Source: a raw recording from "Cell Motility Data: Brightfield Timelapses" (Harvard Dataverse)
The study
Human lung fibroblasts (CCL-151) were embedded in 3D light-crosslinked PEG-peptide hydrogels carrying the RGDS adhesion peptide, with 0 or 10 mM of the self-assembling collagen-mimetic peptide linker CMP1a, to test how the matrix affects cell motility.

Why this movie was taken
It is one recording of a set with three gels per condition and two fields per gel, not chosen for what it shows. This is the 10 mM condition (half of the linker reactive groups), gel 1, field 2, at 37 C and 5% CO2. Grey is transmitted light (laser-scanned brightfield, 10x/0.3); there is no fluorescent marker. It shows one fixed focal plane from a z-stack, so cells above or below it are blurred. 25 frames, 30 min apart, cover 0 to 12 h, about 24 to 36 h after encapsulation. No stimulus during imaging is recorded. The field is 639 µm wide (1.248 µm per pixel). Drift is uncorrected: the whole field shifts by an estimated net 155 µm right and 75 µm up, in steps of up to about 30 µm; shared motion is not migration. Focus and background brightness may also change.

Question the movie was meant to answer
Do fibroblasts in the 10 mM CMP1a gel move or change shape over 12 h, relative to the surrounding gel, and if so how?

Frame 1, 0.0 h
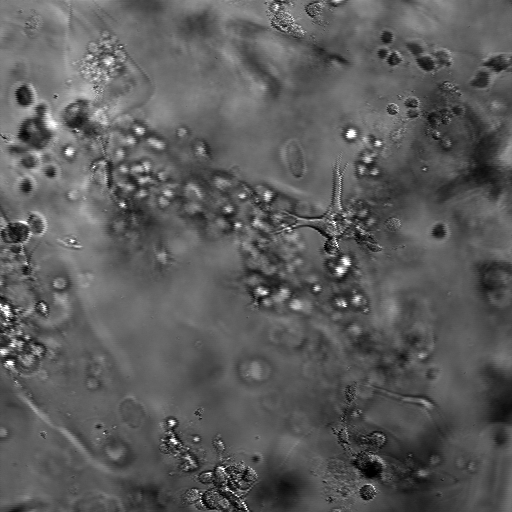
Human lung fibroblasts sit inside a 3D PEG-peptide gel, gripping its RGDS sites through integrins. In 3D matrices generally, a fibroblast extends actin- and microtubule-supported protrusions, anchors their tips and pulls with actomyosin; to advance, it must also open space by cleaving crosslinks, deforming the network or using existing gaps. Here half the linker reactive groups belong to CMP1a, whose assembled collagen-like structures may change the local mechanics and the paths open to a cell. The recording tests whether cells extend, retract or travel relative to the gel.

About a day after encapsulation, the population is mixed. One fibroblast near the centre has already spread into a branched shape, with two arms roughly 70–80 µm long ending in forked tips, so it has probably found adhesion and room to protrude. Slender processes in the lower field suggest other elongated cells, partly out of focus. Many other bodies are round, single or in grape-like clusters, and some are granular. These could be unspread cells, dying cells with blebs, or gel-associated material; transmitted light alone cannot separate them. In the close-up, rounded bodies surround a small spindle and a thin, dark strand that may be a cell process. A single frame shows polarity and spreading, but not yet motility.

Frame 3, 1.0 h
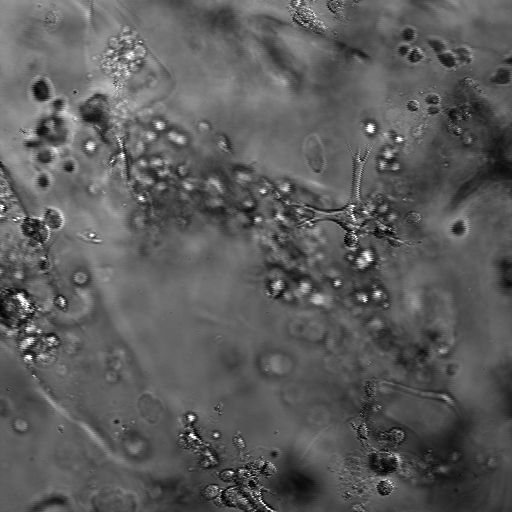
The branched fibroblast near the centre is probing the gel from an anchored position: its tips remodel while its body stays put. Its body and the nearby round bodies share a shift of about 25 µm, which is field drift. Against that shift, the two prongs ending its upper arm splay steadily from roughly 10 to 30 µm apart over the hour and reach slightly farther. Actin polymerization probably drives this search for RGDS sites, with the arm held under tension between adhesions. The body has not followed, so this is protrusion without net migration so far.

On the opposite side from the horizontal arm, a fine pointed process becomes clear beside the dark clustered bodies. It could be a new extension of the same cell, a neighbour, or a process coming into focus.

In the close-up, the dark strand looks longer and sharper, but a focus change could explain that. A star-shaped, blurred body below the dark cluster holds its place to 0.5 h and is gone at 1.0 h, when a small faint body lies about 35 µm nearer the cluster; this may be one cell moving, though a single step cannot show it. Most round bodies keep their spacing, so they show no active movement.

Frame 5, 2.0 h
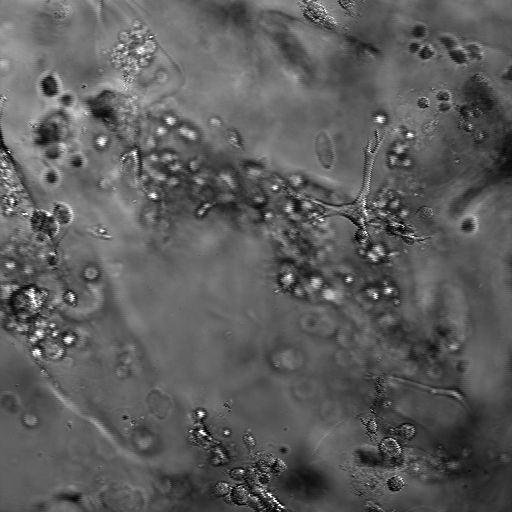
The central fibroblast keeps exploring without advancing: it remodels both arms while its body moves only with the field. At the upper arm, the prong on the side of the neighbouring cluster lengthens and splits into two tips about 15 µm apart, the prong on the far side shortens, and the arm leans the same way. The outermost tips still span nearly 30 µm, so the splay has shifted rather than closed, probably because new actin-driven tips hold on one side while adhesions release on the other. A round body just beyond the tip shifts only about 5 µm farther than nearby objects, too little to show that the arm pushes it. In the horizontal arm, the fork opens at the same place, but its lower prong fades and loses about 10 µm. Near the right edge, another thin process lengthens by roughly 25 µm.

In the close-up, the upper 20 µm of the dark strand is present at 1.5 h and missing at 2.0 h, which could be retraction or tilt out of focus. At the lower edge of the dark cluster, a dumbbell-shaped body about 20 µm long, with a fine pointed tip, becomes distinct. No stalk ties it to the cluster, so it is probably a small whole cell. Most rounded bodies still show no independent movement.

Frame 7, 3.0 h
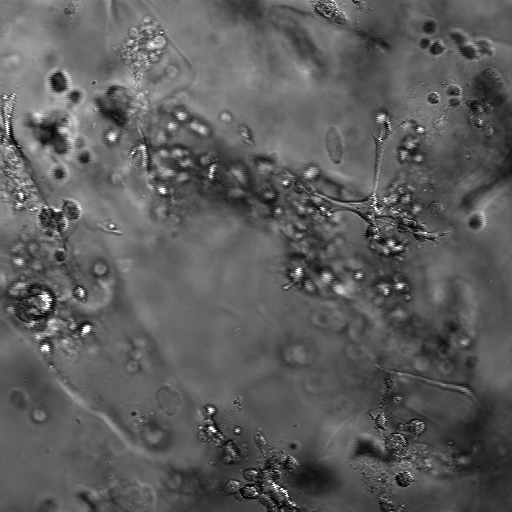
The central fibroblast is shifting its effort among its arms while its body still moves only with the drift. One prong of its upper arm arcs out about 15 µm farther and reaches the edge of a neighbouring cluster, where it persists as a thin curved process, probably held by a new adhesion. The arm below it thins and straightens, and a second prong stands beside the round body at the tip. That body shifts roughly 10 µm relative to nearby objects, mostly sideways across the tip; the arm may be displacing it, but no pull is shown. The horizontal arm's lower prong becomes less distinct, while the process on the opposite side gains about 10 µm, mostly in the first half hour, and its tip frays. Such redistribution fits exploration, not committed migration.

In the close-up, the small dumbbell-shaped cell travels: it curls at 2.5 h and by 3.0 h is a bright rod about 40 µm farther into the dark cluster, while its neighbours keep their spacing. That is active movement, probably a short cycle of protrusion and rear contraction. The strand's missing upper part returns, so its brief loss was more likely focus than retraction. In the lower left cluster, one small body creeps about 13 µm beyond the drift, either actively or carried by a neighbour.

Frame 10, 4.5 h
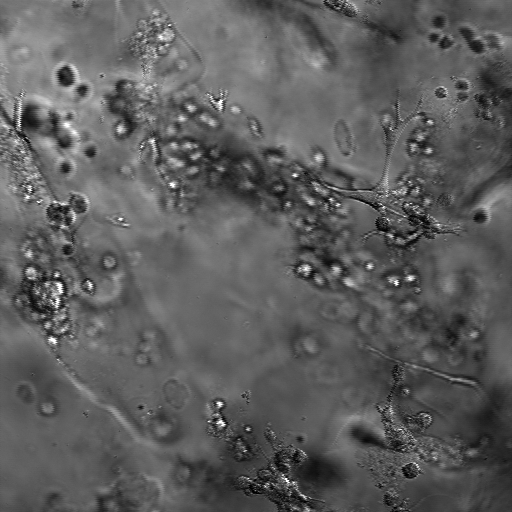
A small cell now migrates clear of its neighbours. In the close-up, the bright rod leaves the dark cluster and covers about 75 µm relative to the gel in steady steps of 25–30 µm per half hour, ending in a shape with splayed tips. Its whole outline, about 20–30 µm long, lies in the focal plane with no trailing stalk, so this is travel of a cell and not the growth of a process. Actin-driven extension at the front and actomyosin contraction behind probably carry it along an existing gap or a path it opens. Nearby rounded bodies stay put, so the gel is not carrying it.

The central fibroblast enters a stronger phase of protrusion without moving its body beyond the field drift by more than a few µm. Its upper arm sends a spike past the round body by 3.5 h, eventually reaching about 35 µm beyond it, and the curved branch resting on the neighbouring cluster sprouts a new spike of its own by 4.5 h. The opposite process gains only a few µm. With arms pulling in several directions, no front dominates. Near the right edge, a thin process keeps lengthening, by roughly 25–30 µm, so elongation without body movement is not unique to the central cell.

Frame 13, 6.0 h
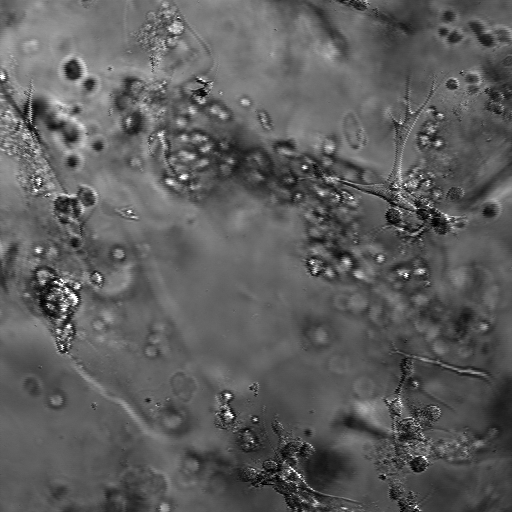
Some cells now do more than probe, and two reverse course. The small migrating cell in the upper field stops its outward run at about 5–5.5 h, draws out a long tapered end, then turns aside about 30 µm and crumples into a frayed shape by 6.0 h. Losing its front and re-spreading would be a normal way for a cell to re-choose direction. Near the right edge, the thin process gains about 10 µm by 5.5 h and then loses about 35 µm in half an hour, leaving two short tips; such a fast loss suggests that its adhesion released and tension pulled it in.

In the lower left cluster, a granular cell mass gathers into a tapering shape and advances about 15–20 µm toward a long strand, while the strand and nearby round bodies move only with the drift. If the strand is the cell's own anchored process, actomyosin is probably hauling the body along it; material rising into focus could exaggerate this.

The central fibroblast still goes nowhere. Its upper arm consolidates into a thicker Y whose prongs gain roughly 10 and 20 µm, while the opposite process loses some of its frayed tip, probably as adhesions stabilize on one side and release on the other. At the lower edge, a process lengthens by about 30 µm, though part may be entering focus.

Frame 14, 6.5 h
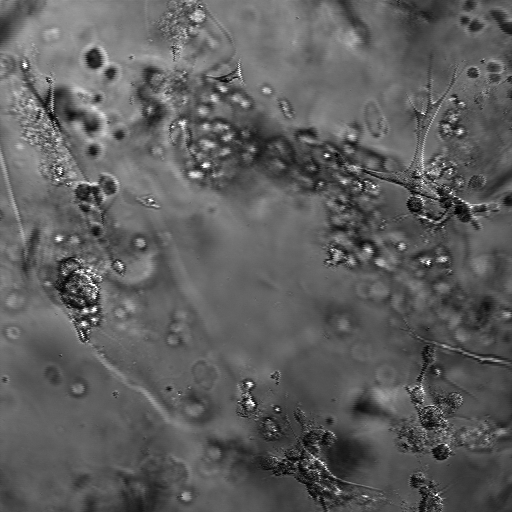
The central fibroblast extends on opposite sides at once, which weakens my 6.0 h reading of adhesions releasing on one side. Relative to its body, which again moves only with a field drift of about 30 µm, one side branch of the upper arm and its neighbouring prong each gain about 10 µm, while the opposite process regains about 10–15 µm and splits into two tips. Actin-driven protrusion probably continues at both ends, so opposing traction would hold the body in place.

In the upper field, the small migrating cell that crumpled at 6.0 h opens into a sharp three-pointed shape with one arm about 30 µm long, while its body moves less than 10 µm. It has probably paused to re-spread, testing several directions before one front wins. Near the right edge, the process that collapsed at 6.0 h is already growing again, now as two branches that each gain roughly 20 µm, so its retraction did not end protrusion there.

The granular mass in the lower left cluster stops advancing and rounds up, so its earlier haul was a burst or partly a focus effect. In the close-up, the spindle and round bodies only drift; a thin spike above them shortens by roughly 10 µm to a beaded tip, suggesting local retraction.

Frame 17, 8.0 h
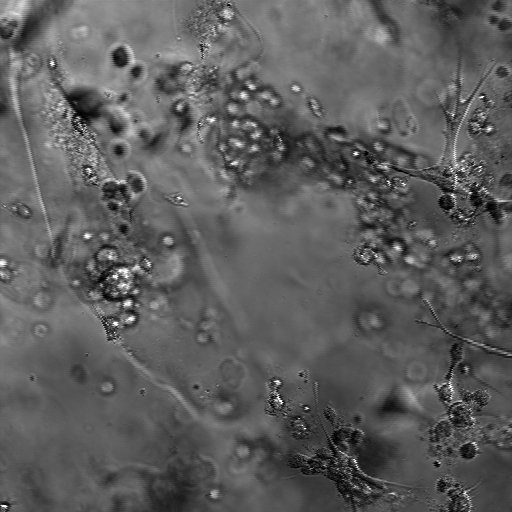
The small cell in the upper field reverses and migrates back the way it came. It stretches at 7.0 h into a spindle about 70 µm long, tapered at both ends and aimed at the dark cluster. By 7.5 h it has shortened to a rod at the cluster's edge, nearly 50 µm on, and at 8.0 h it lies about 30 µm deeper among the clustered bodies. Long stretching followed by shortening fits a new front attaching and actomyosin drawing the rear after it. Its return line runs within a few tens of µm of its outward one, so it may be reusing a gap or softened track, although the gel itself is not resolved.

Other cells redirect protrusions without a shared direction. Near the right edge, the forked process gains roughly 20–25 µm on both branches, probably as actin builds two competing tips. A long spike also sharpens above the lower cluster, by growth or refocusing.

In the close-up, the beaded spike, about 50 µm long, withdraws between 7.0 and 7.5 h while its neighbours only drift. The central fibroblast's body again stays anchored; its outer prong gains only a few micrometres.

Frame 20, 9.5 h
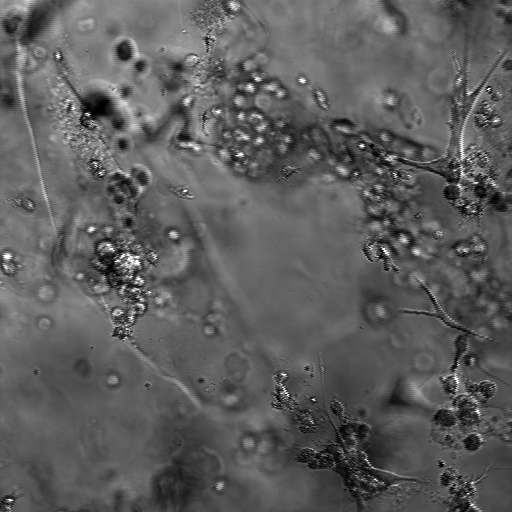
The small migrating cell keeps going: it passes through the dark cluster and out towards its lower side, about 45 µm over the interval relative to the gel, elongated at 8.5–9.0 h and spread with fine points at 9.5 h. Neighbouring bodies hold their places, so it threads between them. It shows that the matrix here allows translocation.

The fork-tipped process near the right edge advances too. Relative to the gel, which drifts about 10 µm, its two tips gain roughly 20 and 30 µm and their branch point moves about 10 µm. Meanwhile the shaft, which had run to the field edge, tapers off within view by 9.0 h. Actin-driven extension in front and actomyosin withdrawal behind would explain this, although the shaft could have tilted out of focus and no cell body is visible.

The dark cluster also sends out a process on another side. It emerges curved at 8.5 h, straightens and reaches about 35 µm farther by 9.0 h, then swings about 25 µm sideways against a dark, bent strand. The long spike above the lower cluster lengthens by about 25 µm, favouring growth.

The central fibroblast's body stays put, while a thin new spike about 25 µm long sprouts beside its middle prong by 9.0 h. The small spindle and neighbouring round bodies only drift.

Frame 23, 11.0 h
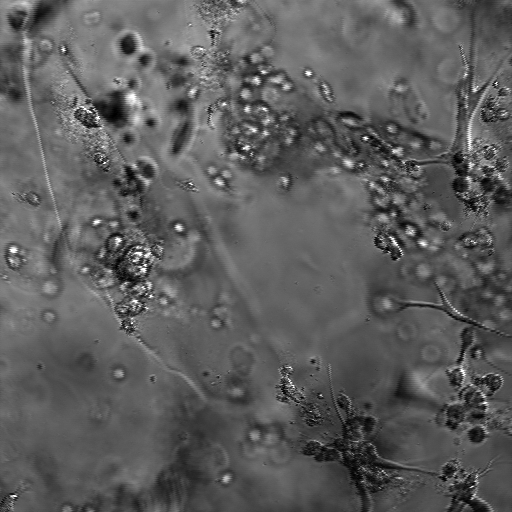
The fork-tipped cell near the right edge seems to choose between its two branches. Relative to the gel, the tip aimed at a blurred round body gains about 10–15 µm and nearly reaches it, while the other shortens by roughly 20 µm; the branch point barely advances. Actin growth and adhesion probably favour one tip as the other releases. The shaft again runs to the field edge, which weakens my 9.5 h reading of rear withdrawal; focus tilt is likelier.

The small migrating cell slows, moving only about 25 µm in the interval. It gathers in from its spread shape, is compact and bright by 10.5 h and leaves the lower edge of the dark cluster by 11.0 h. Rounding probably reflects released adhesions before a new front forms.

The spike above the lower cluster loses about 35 µm between 10.0 and 10.5 h, then regrows about 15 µm by 11.0 h, so a fast retraction is followed by renewed extension. The central fibroblast's body stays put, but its forked horizontal arm narrows to one shorter, straighter process, probably under actomyosin tension.

In the close-up, the bent strand and swinging process at the dark cluster give way after 10.0 h to a detached-looking spindle about 45 µm long, suggesting retraction, although defocus obscures any connection. The small spindle and nearby round bodies only drift.

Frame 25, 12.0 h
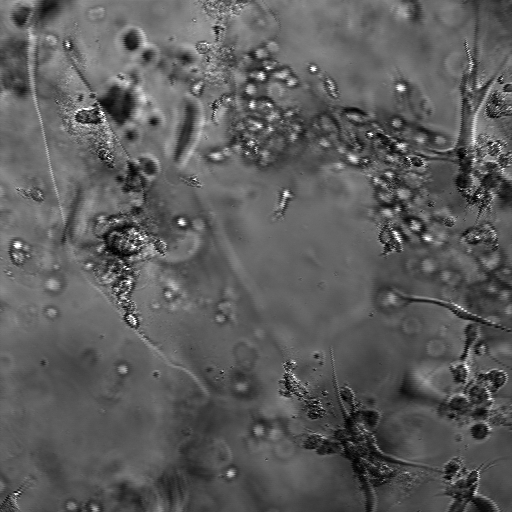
The small migrating cell pushes on beyond the dark cluster. It opens two frayed feet at 11.5 h, then by 12.0 h keeps one and elongates behind it, its centre moving about 25–30 µm over the hour and its tip lying about 40 µm farther out. Choosing one of two fronts lets it step forward. It now lies well past the cluster, on the opposite side from its earlier turning point.

The fork-tipped cell near the right edge makes a similar choice without visible body movement: the branch that was shrinking disappears by 11.5 h, and the surviving tip gains roughly 10 µm beyond the drift to overlap the blurred round body. The remaining shaft is one smooth process, probably because adhesion stabilized one tip while actomyosin withdrew the other.

A granular mass in the left clump gathers into a compact body and moves about 25–30 µm beyond the drift over both half hours, while the clump's tapered lower end stays put. This looks like active contraction or body translocation, though focus change may exaggerate it.

The detached-looking spindle lengthens to about 75 µm, which weakens my retraction reading at 11.0 h. The spike above the lower cluster regrows about 15 µm. The central fibroblast's body remains anchored: large branched cells here remodel their protrusions far more than they migrate, while at least one small cell truly travels.

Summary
Fibroblasts in this gel probably grip RGDS sites through integrins, push protrusions out with actin and pull on them with actomyosin. A body advances only if one side wins and the network gives it room. Over 12 h, large branched cells changed their protrusions repeatedly but kept their bodies in place, while one small cell migrated. The central fibroblast, already branched at 0 h, splayed and then shifted its upper prongs by 2 h, reached a neighbouring cluster with a curved branch by 3 h, built a larger Y by 6 h, extended on opposite sides at 6.5 h, and shortened its horizontal arm by 11 h. The small cell, distinct at the dark cluster from 2 h, ran out through the cluster until about 5–5.5 h, paused and re-spread, turned back by 7 h, passed through the cluster again and was beyond its lower side at 12 h. A granular mass at the left advanced about 15–20 µm by 6 h, then rounded up; one in the left clump moved 25–30 µm by 12 h. Near the right edge, a process lengthened to 5.5 h, collapsed by about 35 µm and regrew as a fork by 6.5 h, gained 20–30 µm between 8 and 9.5 h, and kept one branch by 12 h. Many round bodies only drifted.

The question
Yes for shape, and yes for movement in at least one cell. The central fibroblast's arms (0, 3, 6 and 9.5 h) and the right-edge fork (6–12 h) remodel relative to neighbours that share the drift, yet the central body stays within about 10 µm of the gel. The small cell travels as a whole, with no stalk: about 145 µm out between 1.5 and 5.5 h and about 190 µm back by 12 h, a path of roughly 400 µm at 35–40 µm per hour. Because it reversed, its net displacement is far smaller. The granular masses (4.5–6 h and 11–12 h) may also move, but focus change could exaggerate it, and the right-edge cell's body is never in view. The small cell's type is not marked; it is probably a fibroblast. One focal plane hides vertical travel, and one field without the 0 mM comparison cannot show what CMP1a does.

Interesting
1. The central fibroblast extends tens of µm without moving its body, while a small compact cell nearby travels for hours. Dermal fibroblasts in degradable PEG gels are also multipolar, with vinculin at protrusion tips (PMC3857815), and in fibrin gels fibroblasts extend and retract without body movement, possibly for lack of traction (PMC4623072). Balanced traction, a confining network or cell size could explain the contrast here. I am confident of it, unsure of the cause. Severing one arm by laser, bead-based traction mapping, and separate myosin or protease inhibition would distinguish these.

2. The small cell turns round at about 5.5–7 h and returns close to its outward line. It may reuse a gap or a track it opened, or the cluster's edge may guide it; one cell cannot decide. Imaging a labelled gel in 3D, and asking whether later cells follow the same line, would test for a track.

3. The right-edge fork keeps the branch that reaches a blurred round body and loses the other (9.5–12 h). Contact or local adhesion may stabilize the winner, but one event could be chance, and overlap is not contact. Imaging F-actin and paxillin in 3D across many forks would test whether survival follows contact.

4. The lower cluster, grape-like at 0 h, carries processes on several sides by 9.5 h, and by 10.5–12 h one appears to meet a neighbouring cluster. Clusters may contain viable cells that spread late and connect. I am moderately sure of new spreading, despite possible refocusing, but not of connection. Live/dead staining with membrane-labelled z-stacks would test both.

